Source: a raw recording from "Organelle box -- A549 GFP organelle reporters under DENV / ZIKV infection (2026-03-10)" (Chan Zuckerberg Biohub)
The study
Live A549 human lung adenocarcinoma cells, each well carrying one GFP-tagged organelle marker, were imaged every 6 h on a spinning-disk confocal in four conditions: two uninfected wells, one with Dengue virus and one with Zika virus. The collection allows organelle and cell appearance to be compared with and without infection.

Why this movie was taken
It is one of 31 uninfected control fields with this marker (wells A2 and B2); this one is from well A2. Left panel: GFP-tagged H2BC21, a chromatin marker, as the archive's maximum projection, which may not span the cells' whole depth; shown with gamma 0.7, and the brightest parts can saturate. Right panel: label-free phase of the same field, one plane, reconstructed from brightfield. Scale 0.353 µm per pixel. Only 4 frames, at 0, 6, 12 and 18 h after the first; cells can move, divide or detach unseen between them. No correction for bleaching, drift or focus was added. No virus was given to this well. Nobody chose the field for what it shows, and it may overlap others from its well.

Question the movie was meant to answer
How do the number, position, shape and chromatin appearance of uninfected cells compare across the four time points, as a baseline for the infected wells?

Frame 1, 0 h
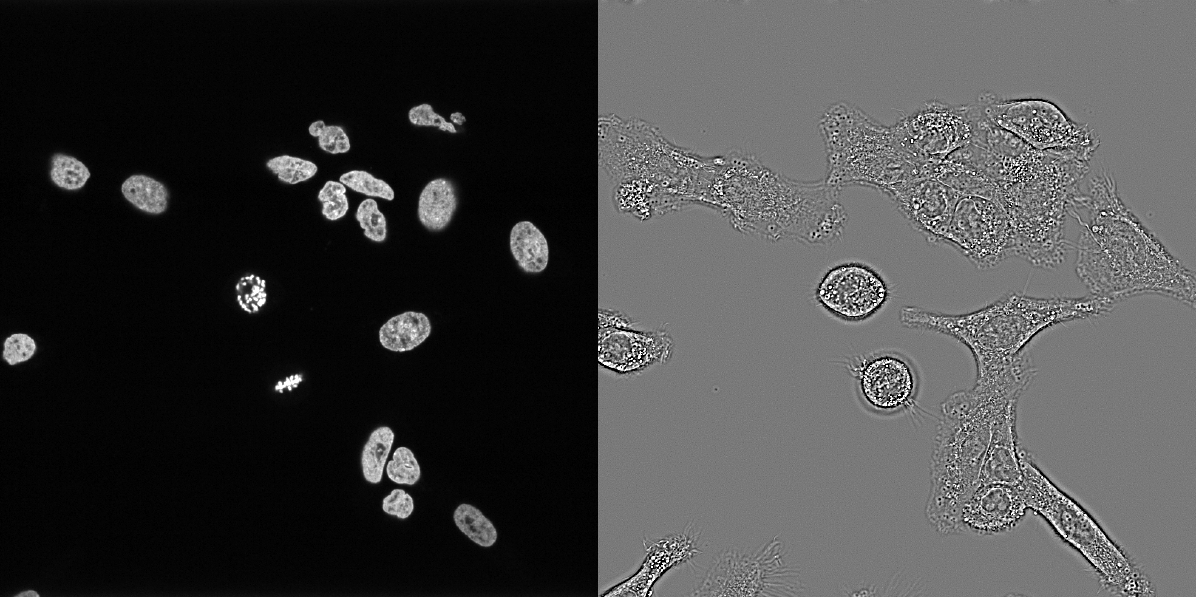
These are A549 lung adenocarcinoma cells, an epithelial line that spreads on its substrate, crawls and, in other work, doubles in roughly a day. The GFP-tagged histone H2B (H2BC21) is built into nucleosomes, so its signal maps DNA packing, while phase shows the cell bodies. With no virus in this well, the 18 h series asks how much nuclei divide, move and change shape on their own, the baseline for Dengue and Zika wells.

The population is sparse and proliferating. About 17 nuclei are in interphase, their chromatin finely textured around H2B-poor holes that are probably mostly nucleoli. Their cells lie flat, joined in loose islands and chains with open substrate between them. Several nuclei are lobed or notched, and one near the upper edge of the main island has a detached-looking fragment, possibly a micronucleus. Such irregularity therefore exists without infection.

Two neighbouring cells are in mitosis and have rounded up. One holds condensed chromosomes in a hollow shell, fitting late prophase or prometaphase; the other has gathered them into a plate seen edge-on, with arms projecting, at or near metaphase, and thin retraction fibres still tether it to the substrate. Their intense H2B signal reflects compaction rather than extra histone expression. Both should finish dividing well before the next frame.

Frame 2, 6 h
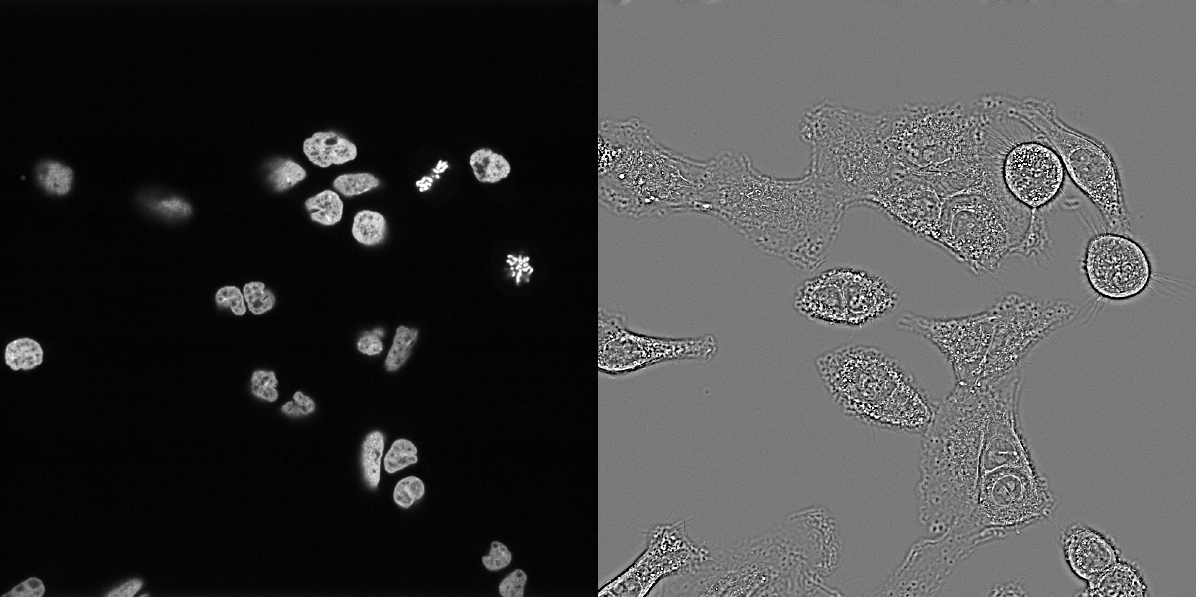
The untreated population keeps dividing: visible nuclei or chromosome sets rise from about 19 to 24, four of the five probably by division and one by entry at the lower border. Each cell in mitosis at 0 h has been replaced by two small nuclei with decondensed H2B texture, so both probably completed chromosome segregation and rebuilt nuclei unseen. The paired nuclei remain close, and their cells are flattening again. Several are notched, suggesting irregular shapes can follow ordinary division.

A large nucleus below the main island has also given way to two smaller ones, and a pair of compact, touching cells lies near the lower edge, where an elongated cell was. Both are probably divisions.

Two other cells have now rounded up, roughly where large oval nuclei lay, possibly in G2 at 0 h. One shows a chromosome rosette, fitting prometaphase or metaphase seen from a pole; it had linked the main island to the lower chain, and its rounding broke that link, leaving retraction fibres. The other has two clusters with fragments between, either early anaphase with lagging chromatin or a gapped plate.

The fragment beside the upper nucleus is no longer distinguishable. Blurred upper-left nuclei probably reflect focus, not chromatin loss.

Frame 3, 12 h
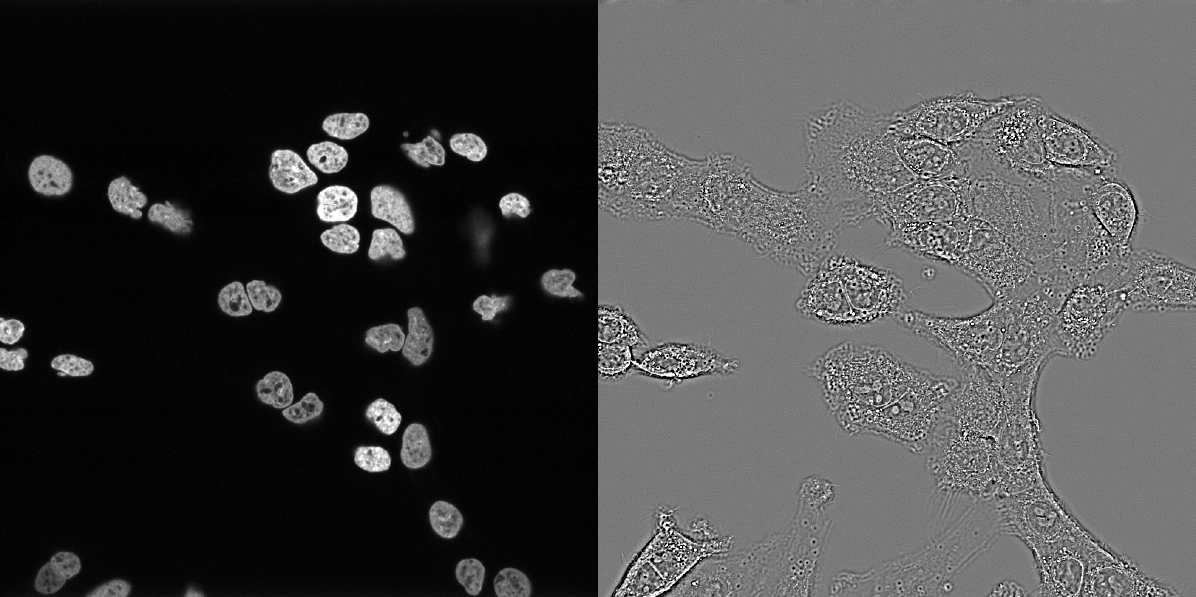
The population is dividing and re-spreading into a more continuous sheet: visible nuclei rise from about 24 to 35. Position matching suggests about seven divisions, with the rest probably entering at the borders, as the compact pair at the left edge may have done. No nucleus holds condensed chromosomes now. Two irregular interphase nuclei flank the rosette's former site, and a thin bridge with a dense dot, probably a midbody, joins their cells, so these are probably sisters in late cytokinesis. A similar dotted bridge links two cells where one elongated cell lay at the upper edge, pointing to another division.

Where the gapped chromosome figure was lies a jagged nucleus with two small H2B-positive bodies, in a cell as granular as that mitotic one. If it is a daughter, lagging chromatin may have formed micronuclei, a segregation error without virus, but the lineage is unproven.

Single nuclei in the lower chain, the upper-left arm and the top of the island have each been replaced by two, and the lower island holds one more. The two close nuclear pairs have enlarged, consistent with interphase growth. The upper-left nuclei are sharper, supporting focus as the cause of their blur.

The rosette's probable daughters help rejoin the main island and lower chain, whose smooth concave edge suggests contractile tension.

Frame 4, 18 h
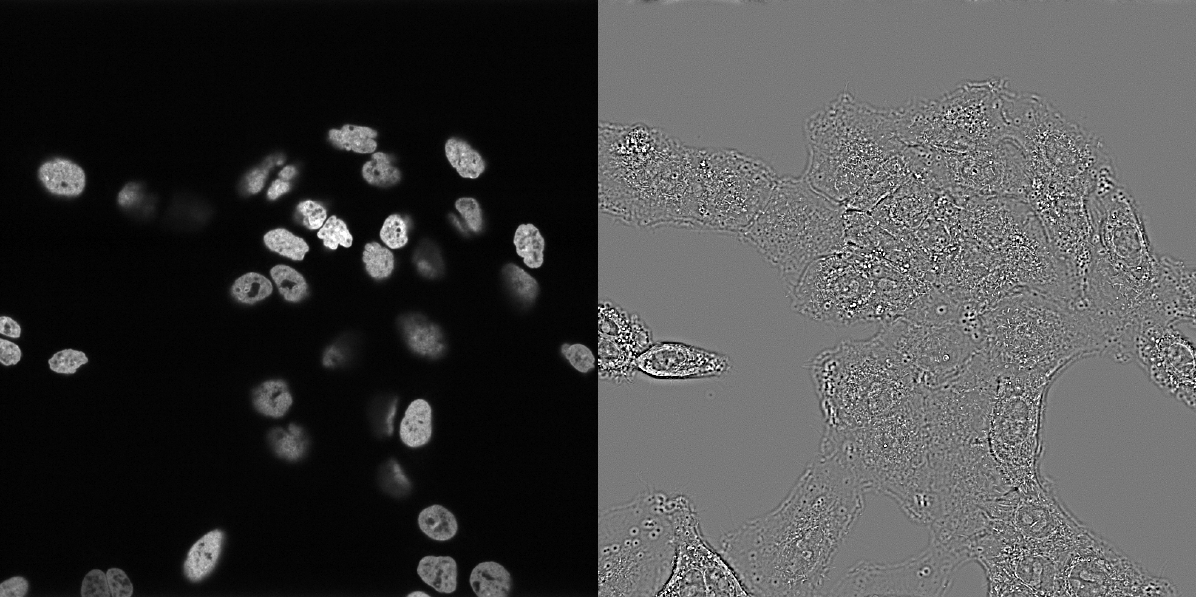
The cells are now mainly spreading and knitting together, with less visible increase in number: nuclei go from about 35 to about 38, a difference within the uncertainty from faint nuclei and edge crossings. Cell cover grows from roughly 45% to 53% of the field. The bay between the main island, the upper daughter pair and the lower chain has closed, and both older pairs, which only touched neighbours at their margins before, are now built into the sheet, probably through lamellipodial crawling and new cell–cell contacts. A nucleus from the lower border now sits well inside the field, within a broad cell reaching the sheet; it was already counted in part, so its move adds nothing to the total.

No condensed mitotic chromosomes are visible, but two large island nuclei have apparently each given way to two, one to a compact, irregular, bright pair and one to a pair of elongated nuclei; both are probably unseen divisions. The nuclei of both older pairs have drifted apart, one pair keeping large H2B-poor holes.

Several central nuclei are dim or cut to a crescent beside sharp neighbours, and the upper-left arm is blurred again, which fits differing heights or focus better than chromatin loss. The possible micronuclei can no longer be traced.

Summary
These A549 cells divide as rounded single cells, then re-flatten, crawl and join their neighbours. H2B follows their chromatin from textured interphase nuclei to compact chromosomes and back. At 0 h about 19 nuclei or chromosome sets lay in loose islands; two neighbouring cells were in mitosis, one with a chromosome shell and one with a plate. By 6 h each had been replaced by a close pair of decondensed nuclei, so both probably divided unseen. Two other cells had rounded up with condensed chromosomes, one of them breaking the link between island and chain, and visible nuclei reached about 24. By 12 h those cells had flattened, none held condensed chromosomes, and about 35 nuclei were visible, through about seven probable divisions and some probable immigration. Thin bridges with a midbody-like dot joined two probable sister pairs, one of them flanking the former rosette and helping to restore the lost link. By 18 h spreading cells had closed the bay between island and chain and built both older daughter pairs into the sheet, while the count rose only to about 38. The field was proliferating, then increasingly connected, with open substrate still left and no obvious cell death.

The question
The movie answers partly. Visible nuclei roughly doubled (19, 24, 35, 38), but crawling across the field edge contributes, so this is not a pure division rate. The seven probable divisions from 6 to 12 h are near the five or six expected from A549 doubling times of 19–24 h in other work (PMC6039982, PMC7781920). Three other uninfected fields also gained nuclei, but not all slowed after 12 h, so that slowing is not a general baseline. Position changed from sparse islands and chains to a connected sheet, with cell cover rising from about 33% to 53% of the field. Cells were rounded in mitosis at 0 and 6 h and mostly flat afterwards. Interphase nuclei ranged from oval to lobed or notched throughout, with textured H2B and H2B-poor holes; condensed chromosomes appeared only at 0 and 6 h. Blurred or dim nuclei at 6, 12 and especially 18 h limit chromatin comparison, and the typical H2B signal also falls over time in the other uninfected fields, so dimming alone should not be read as a chromatin change. As one untreated field, it shows baseline variability but cannot reveal viral effects.

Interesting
1. Mitotic cells came as neighbours twice: two at 0 h, two others at 6 h, and a third cell beside the 6 h pair probably divided before 12 h. They could be sisters sharing cell-cycle timing, or respond to local conditions. Low confidence, since so few cells could cluster by chance. Imaging every 5–10 min over two generations would test whether they are sisters.

2. The gapped chromosome figure at 6 h was followed at its site by a jagged nucleus with small H2B-positive bodies at 12 h, in a similarly granular cell. This could be spontaneous missegregation producing micronuclei. In other work ruptured micronuclei can recruit cGAS, though rupture alone is not sufficient (PMC9894866), so they matter to an infection baseline. Low to moderate confidence; lineage is unproven. Faster z-stacks with centromere and lamin labels would test it.

3. As the sheet closed, several nuclei became dim or crescent-shaped beside sharp neighbours at 18 h. Crowded cells may overlap or hold their nuclei at different heights. Moderate confidence; field tilt or focus could contribute, as in the upper-left nuclei at 6 and 18 h, and blurred nuclei also appear after 0 h in other uninfected fields. Full-depth stacks with a membrane marker would distinguish these.

